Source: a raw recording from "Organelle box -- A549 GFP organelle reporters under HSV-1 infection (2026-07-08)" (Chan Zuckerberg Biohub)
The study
Live A549 human lung adenocarcinoma cells, each well carrying one GFP-tagged organelle marker (SEC61B, TOMM20, TOMM70, PEX3 or ATP1B3), are filmed uninfected or after adding mCherry-tagged herpes simplex virus 1 (HSV-1) at MOI 3.

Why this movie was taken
It is one field of many in a collection following organelles during infection; with this marker there are 32 infected fields (wells B4, C4) and 18 uninfected control fields (wells A4, D4). This field is from infected well B4. Top left: GFP-PEX3, marking peroxisomes, as a maximum projection that may not span the cells' whole depth. Top right: label-free phase, one plane. Bottom left: the virus's mCherry, a signal that fills infected cells, one plane. Bottom right: Hoechst (DNA), one plane. Spinning-disk confocal, 0.351 µm per pixel; 7 frames at 0, 3, 6, 9, 12, 15 and 18 h after virus was added. Cells can move, divide or detach unseen between frames. Fluorescence is reduced in size and shown at fixed contrast with gamma 0.7; the brightest parts can saturate. Bleaching, drift and focus are not corrected. Fields of one well may overlap and are not independent replicates. The field was not chosen for what it shows.

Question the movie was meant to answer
Do peroxisomes, nuclei, cell shape and the viral mCherry signal change over 18 h after virus addition, and if so, when and in which cells?

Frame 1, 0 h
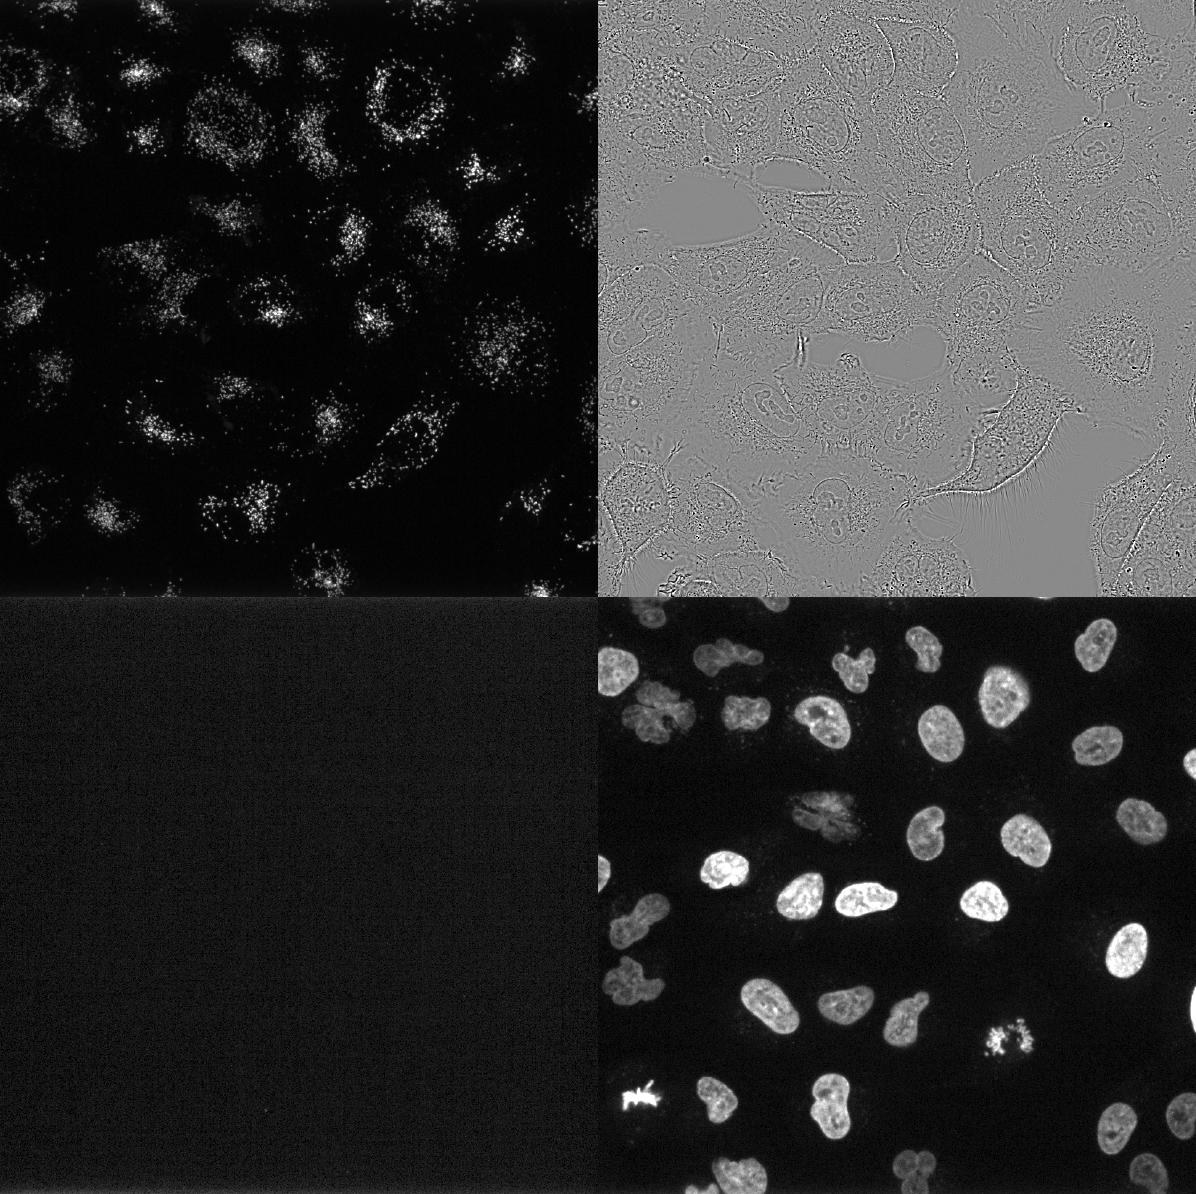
These A549 cells form a spread epithelial sheet with a few cell-free gaps, and each carries many peroxisomes, small organelles that oxidise very-long-chain fatty acids, handle peroxide and help make ether lipids. PEX3 sits in their membrane and recruits other membrane proteins via PEX19, so each GFP punctum marks roughly one peroxisome or a tight cluster. In other work, peroxisomes also host MAVS antiviral signalling, which HSV-1 dampens (PMC5320731), and HSV-1 can increase peroxisome numbers (PMC9366835). HSV-1 delivers its DNA to the nucleus, replicates there and pushes host chromatin aside, so the experiment asks whether peroxisomes and nuclei change as viral mCherry appears.

At 0 h virus has only just been added, so the cells give a baseline before viral genes are expressed, and no mCherry rises above background. Most cells gather their peroxisomes beside the nucleus, probably around the microtubule-organising centre, while others scatter them more evenly. The sheet is proliferating: one cell has condensed chromosomes in a ring, suggesting prometaphase, with retraction fibres at its edge and peroxisomes excluded from its middle; another carries a compact, metaphase-like plate. Several interphase nuclei are already lobed or deeply folded, so such shapes cannot later be taken, by themselves, as signs of infection.

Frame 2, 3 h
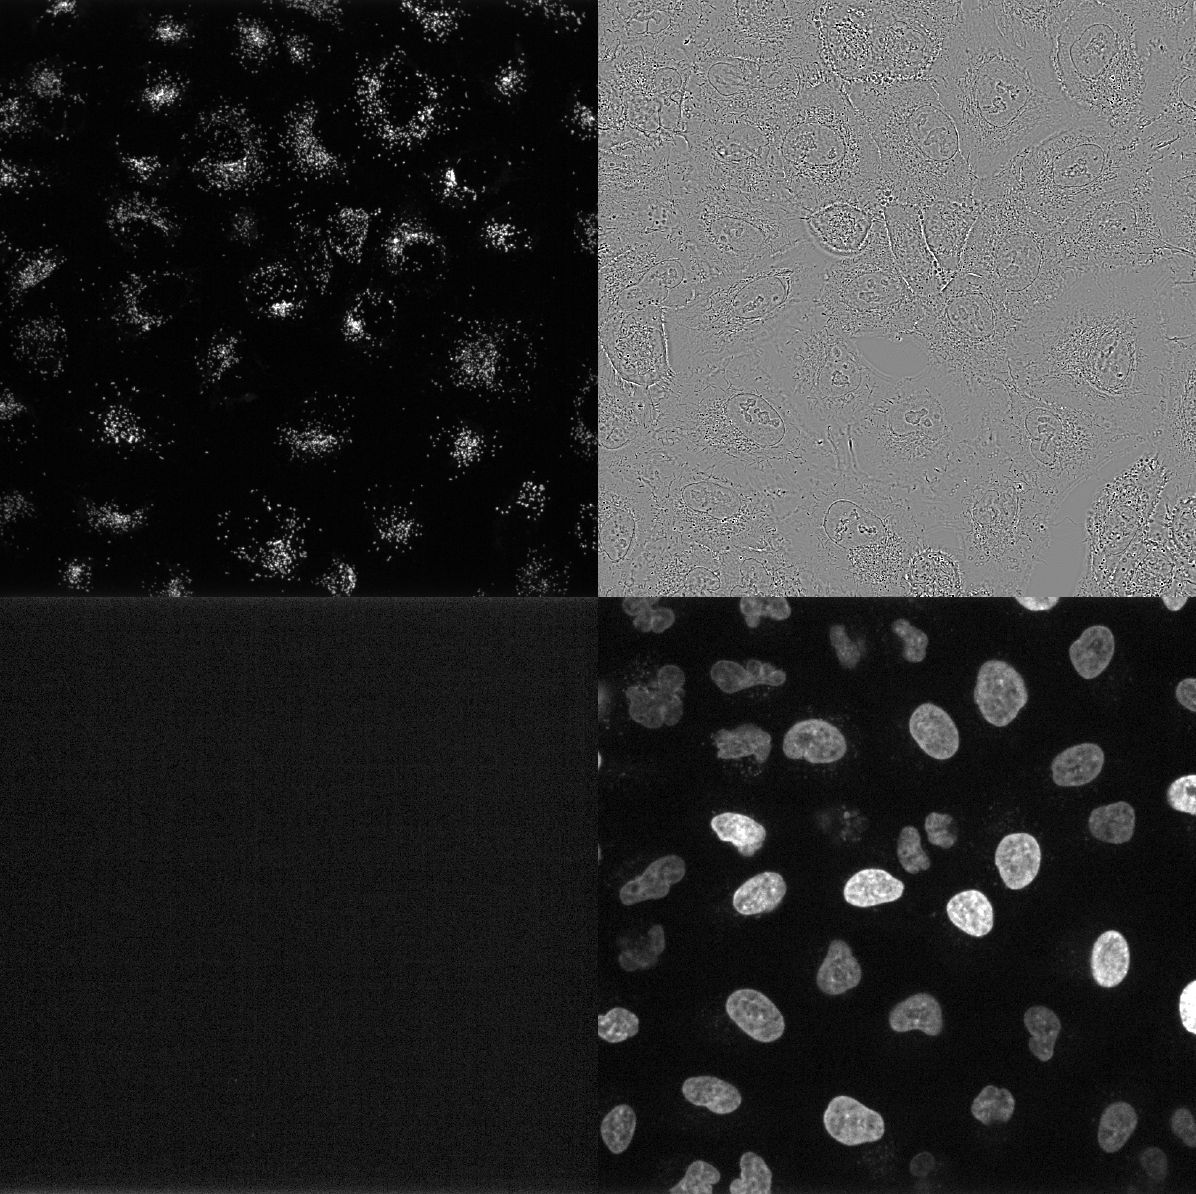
Three hours after virus addition, the sheet is still behaving like growing epithelium, completing divisions and spreading. The cell that was in prometaphase has lost its retraction fibres. Two lobed interphase nuclei now lie nearby, each with its own peroxisome cluster, so it probably divided and shared its peroxisomes between daughters that flattened into the gap. The metaphase-like plate is also gone, with interphase nuclei nearby that may be its daughters. Two small, neighbouring nuclei in closely apposed, angular cells probably come from another division, of a cell with a bean-shaped nucleus. Cells have closed most of the large gap and narrowed the central one.

One cell with a deeply folded nucleus has contracted into a compact, round body with only faint DNA specks. It may be dying, or its nucleus may have lifted above the Hoechst plane.

mCherry is still absent, and most peroxisomes remain juxtanuclear with no consistent change. This does not exclude infection: virus may already have entered, with the reporter still too scarce to detect.

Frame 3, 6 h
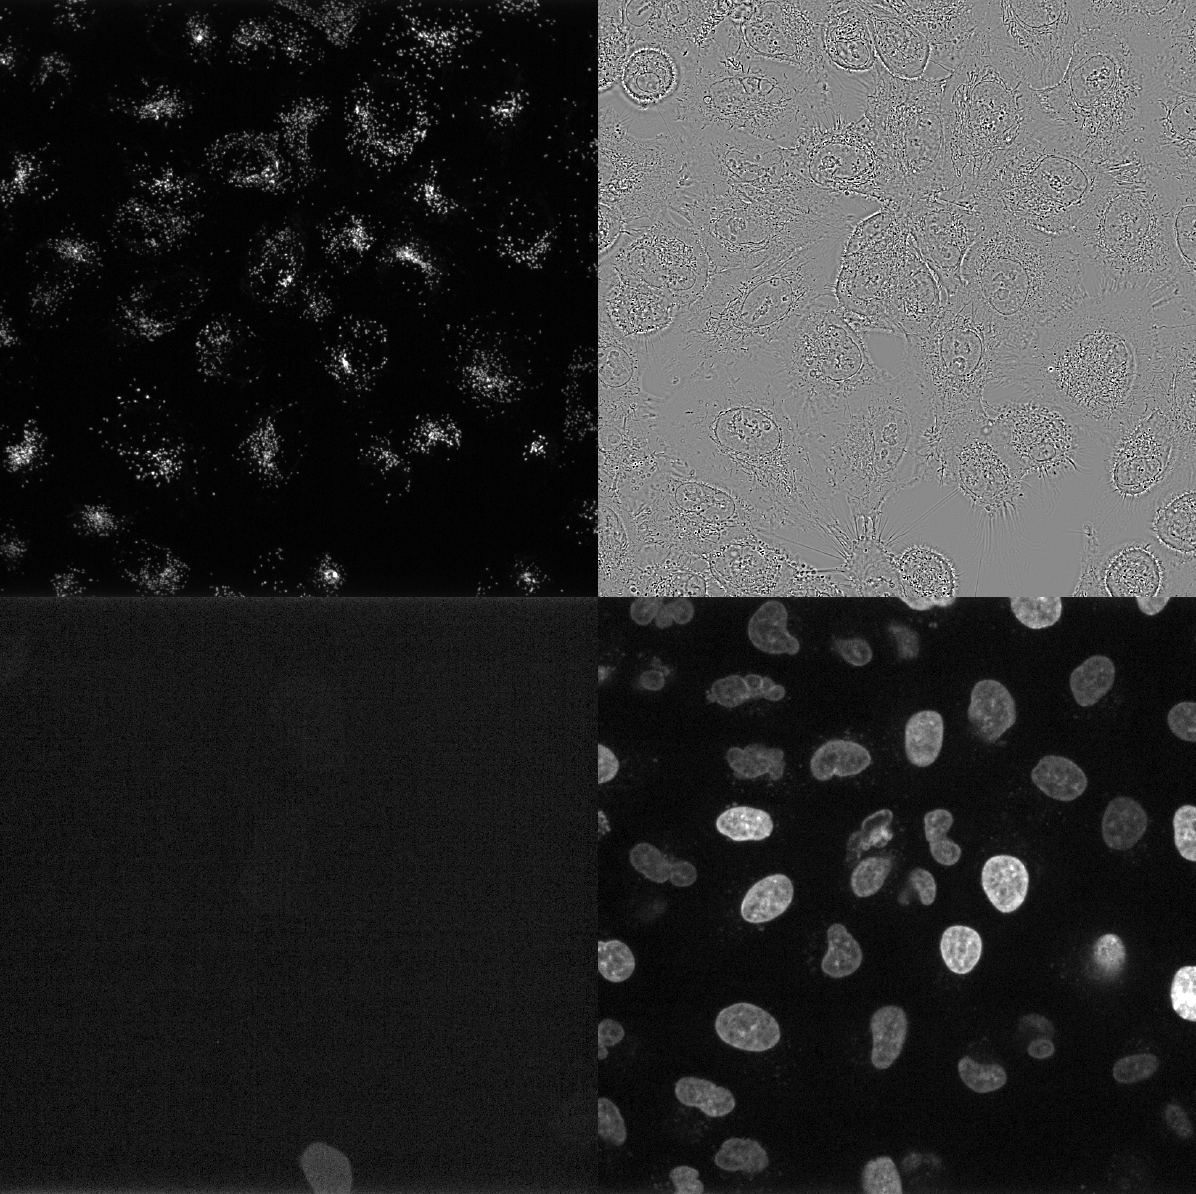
Viral gene expression has now become visible: one compact, rounded cell at the sheet's lower margin is filled with mCherry, so HSV-1 has probably entered it and switched on its genes. The cell was already compact at 3 h, so its rounding preceded detectable reporter. Its peroxisomes were clustered then too and remain so, giving no sign of proliferation. About four others, including a large central cell and the cell below it, sit barely above background. The uneven onset probably reflects differences in viral dose and cell state.

The sheet's earlier spreading has partly reversed, its cover slipping from about 92% to 88% of the field. Cells beside the lower-right gap have pulled back on retraction fibres, widening it, and several others, mostly mCherry-negative, have thickened or rounded. Ordinary motility can make single cells retract, but uninfected sheets kept spreading or stayed closed over the same hours, so early infection weakening adhesion before the reporter shows is the likelier cause. Some of their nuclei blur or dim, probably by leaving the Hoechst plane.

A deeply folded nucleus is again visible where the compact cell's DNA had faded at 3 h, favouring displacement over death. Elsewhere, peroxisomes show no consistent change.

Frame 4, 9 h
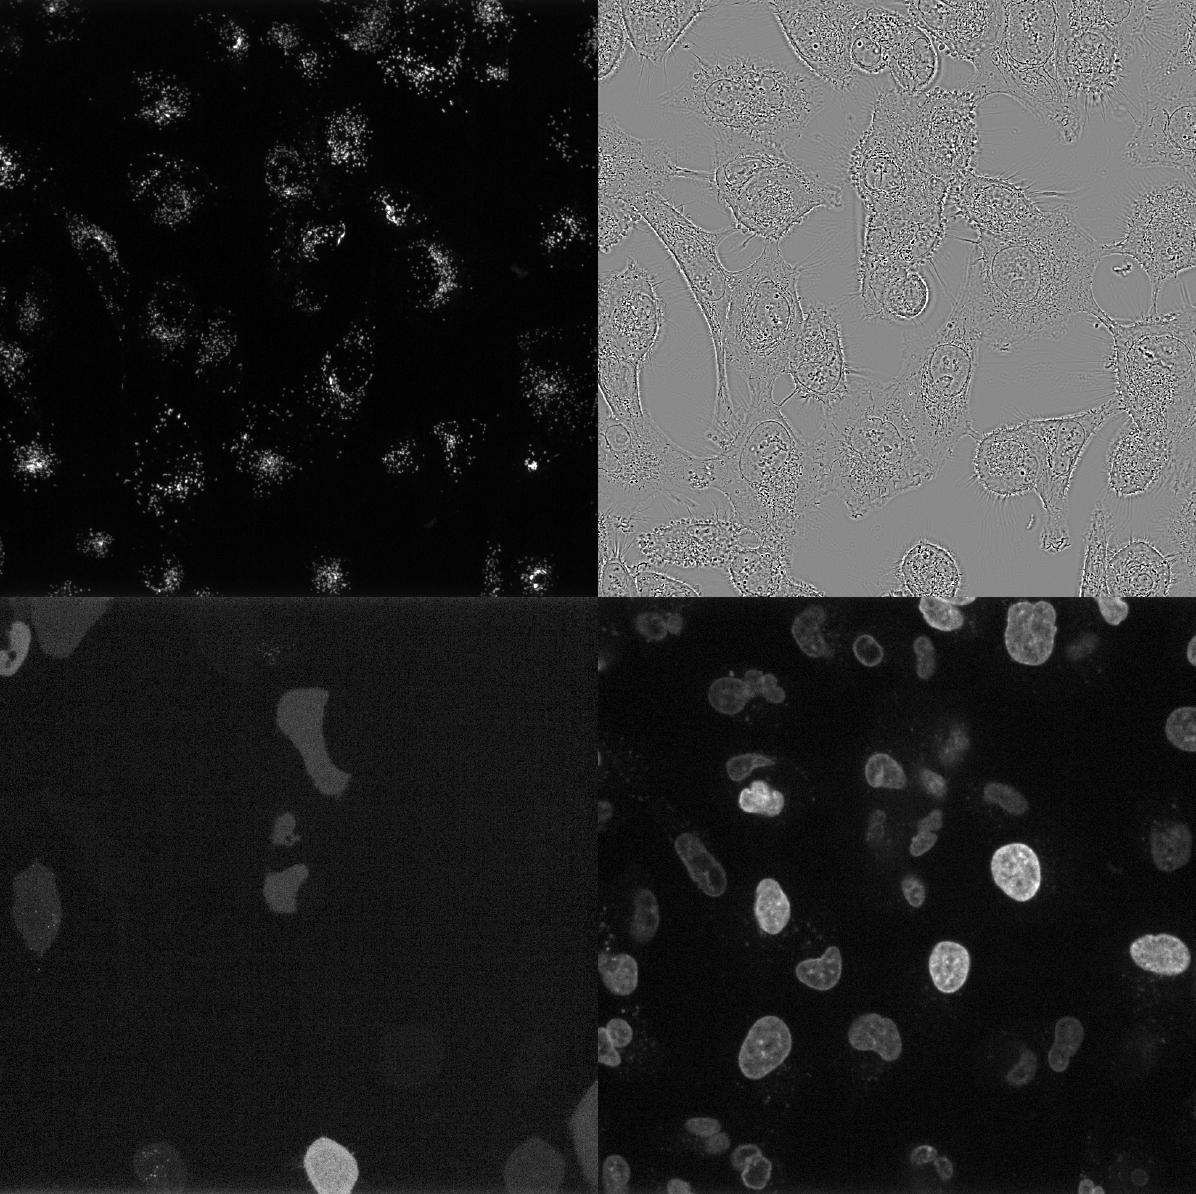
Viral gene expression is now spreading through the population: about thirteen cells carry mCherry, four of them barely, and the first positive cell has brightened. Several cells that sat barely above background at 6 h, including central ones, are now clearly positive, supporting that earlier hint. Onset remains staggered; in other work onset differed by more than 3 h between cells even at MOI 5 (PMC5671993).

Some nuclei now have Hoechst-bright rims and dark interiors, most clearly one near the top and a pair at the lower margin, where mCherry is weak and speckled. Expanding viral replication compartments probably push chromatin outward. A spindle-shaped cell has a similar nucleus and only a trace of mCherry, so chromatin can move while the reporter is still barely detectable; several spread negative cells keep evenly textured nuclei.

The sheet has broken into clumps and elongated cells joined by thin processes. Many negative cells retract too, consistent with weakened adhesion or pulling by neighbours. Peroxisomes follow the new shapes, stretching along the spindle cell, but show no consistent proliferation.

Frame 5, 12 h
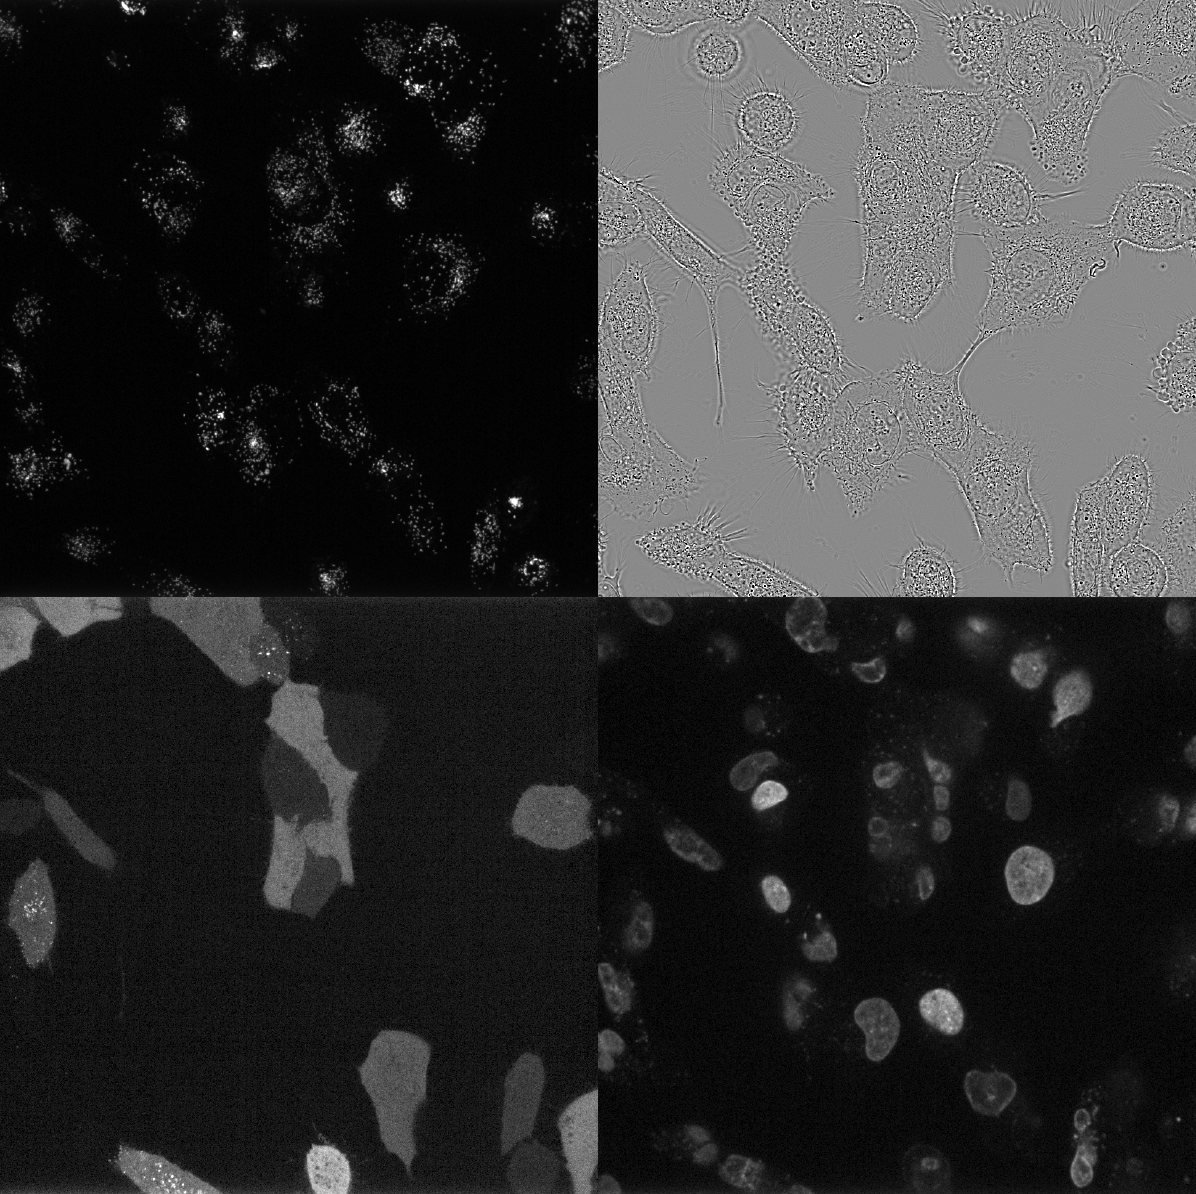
HSV-1 gene expression has now reached much of the field, with mCherry in about 19 cells. The spindle-shaped cell whose nucleus had already marginated its chromatin has gone from a trace of mCherry to clearly positive, so its nuclear remodelling began while the reporter was still scarce. A faint cell near the lower gap has also brightened and spread out, and its nucleus now has a DNA-rich rim and a darker interior, consistent with replication compartments displacing chromatin.

In the central clump, separate positive patches have become one continuous, evenly mCherry-filled domain around several small nuclei, with few internal borders in phase. The patches already matched in brightness at 9 h, so they may have been parts of one cell partly covered by negative neighbours. Fusion through viral glycoproteins is also possible. Dimmer neighbours keep sharp boundaries.

Infection remains uneven: a large spread cell stays negative with an evenly textured nucleus, while an upper-left negative cell has rounded into a ball. Peroxisomes tighten in compact cells and lie more scattered through the central clump, probably following cell shape, without clear proliferation.

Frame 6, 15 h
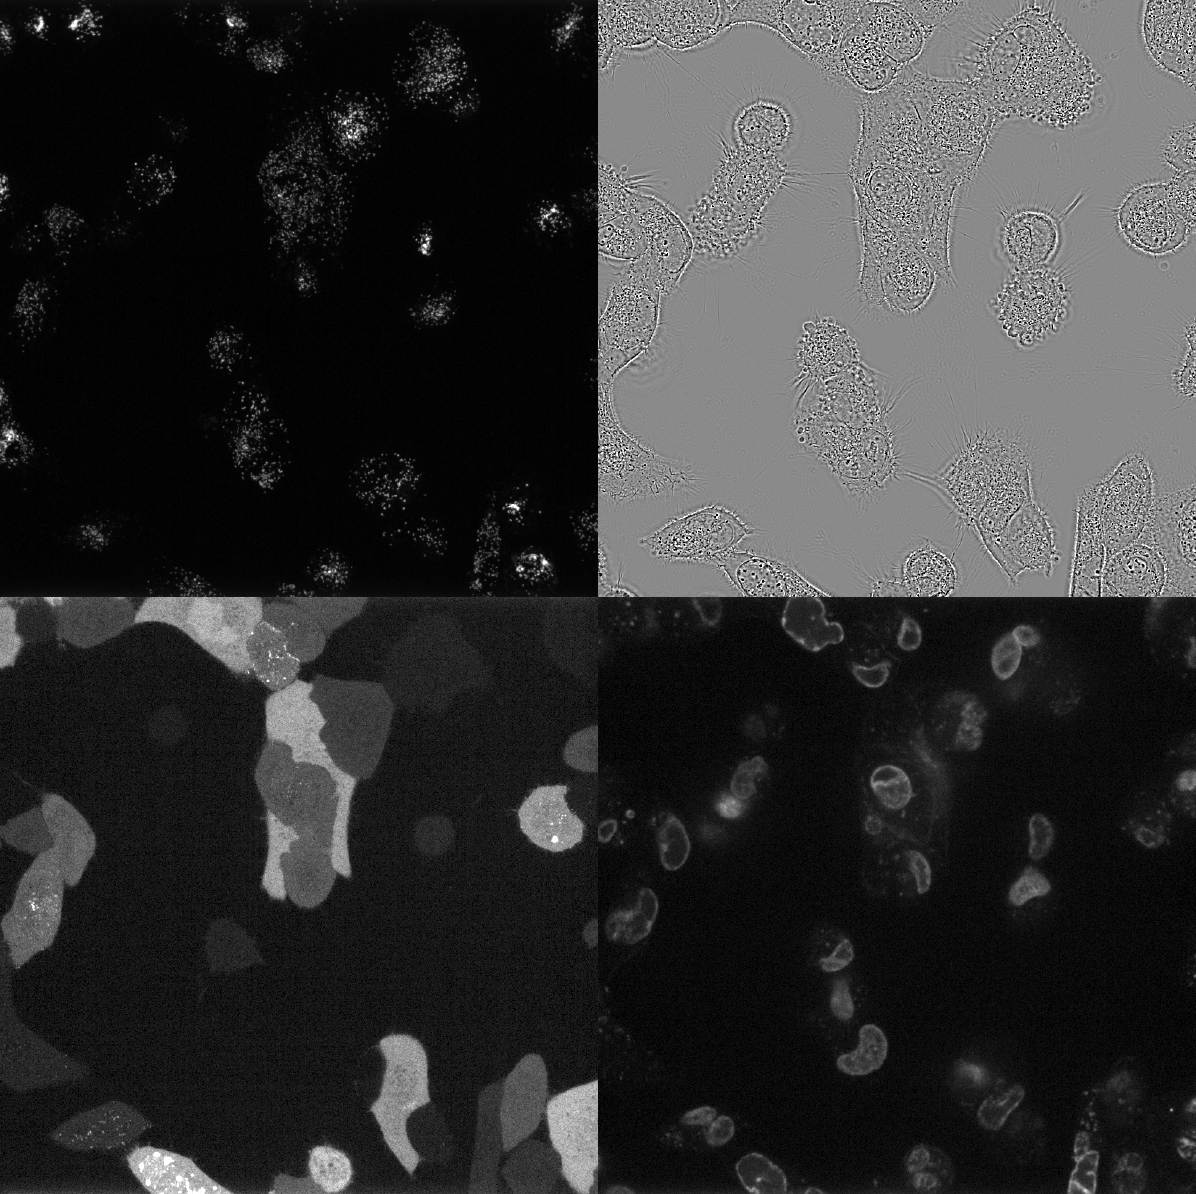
Infection has become widespread: HSV-1 gene expression now shows in roughly 30 cells, many only faintly, and most earlier positives have brightened. Two rounded cells, one upper left and one right of centre, have just become faintly positive; the upper-left one was already a negative ball at 12 h, so rounding again precedes detectable reporter.

Most in-focus nuclei of positive cells now have Hoechst-bright rims and dark interiors, consistent with expanding replication compartments displacing chromatin. The kidney-shaped nucleus of an mCherry-negative cell still has chromatin spread throughout, with only a modest rim, so marked margination goes with infection. In the central clump, two dimmer mCherry areas that differed by about 30% in brightness at 12 h now match and form one domain holding at least two rimmed nuclei, compatible with fusion or overlap. Its sharp border with the bright domain argues against mixing between them.

Cells are also losing their spread form. The large negative cell has collapsed into a blebby ball with a smaller nucleus, from undetected infection, stress or death. Another upper-left ball has left view, perhaps detached. Peroxisomes redistribute with shape, scattering through the central clump but staying clustered in some round cells, without clear proliferation.

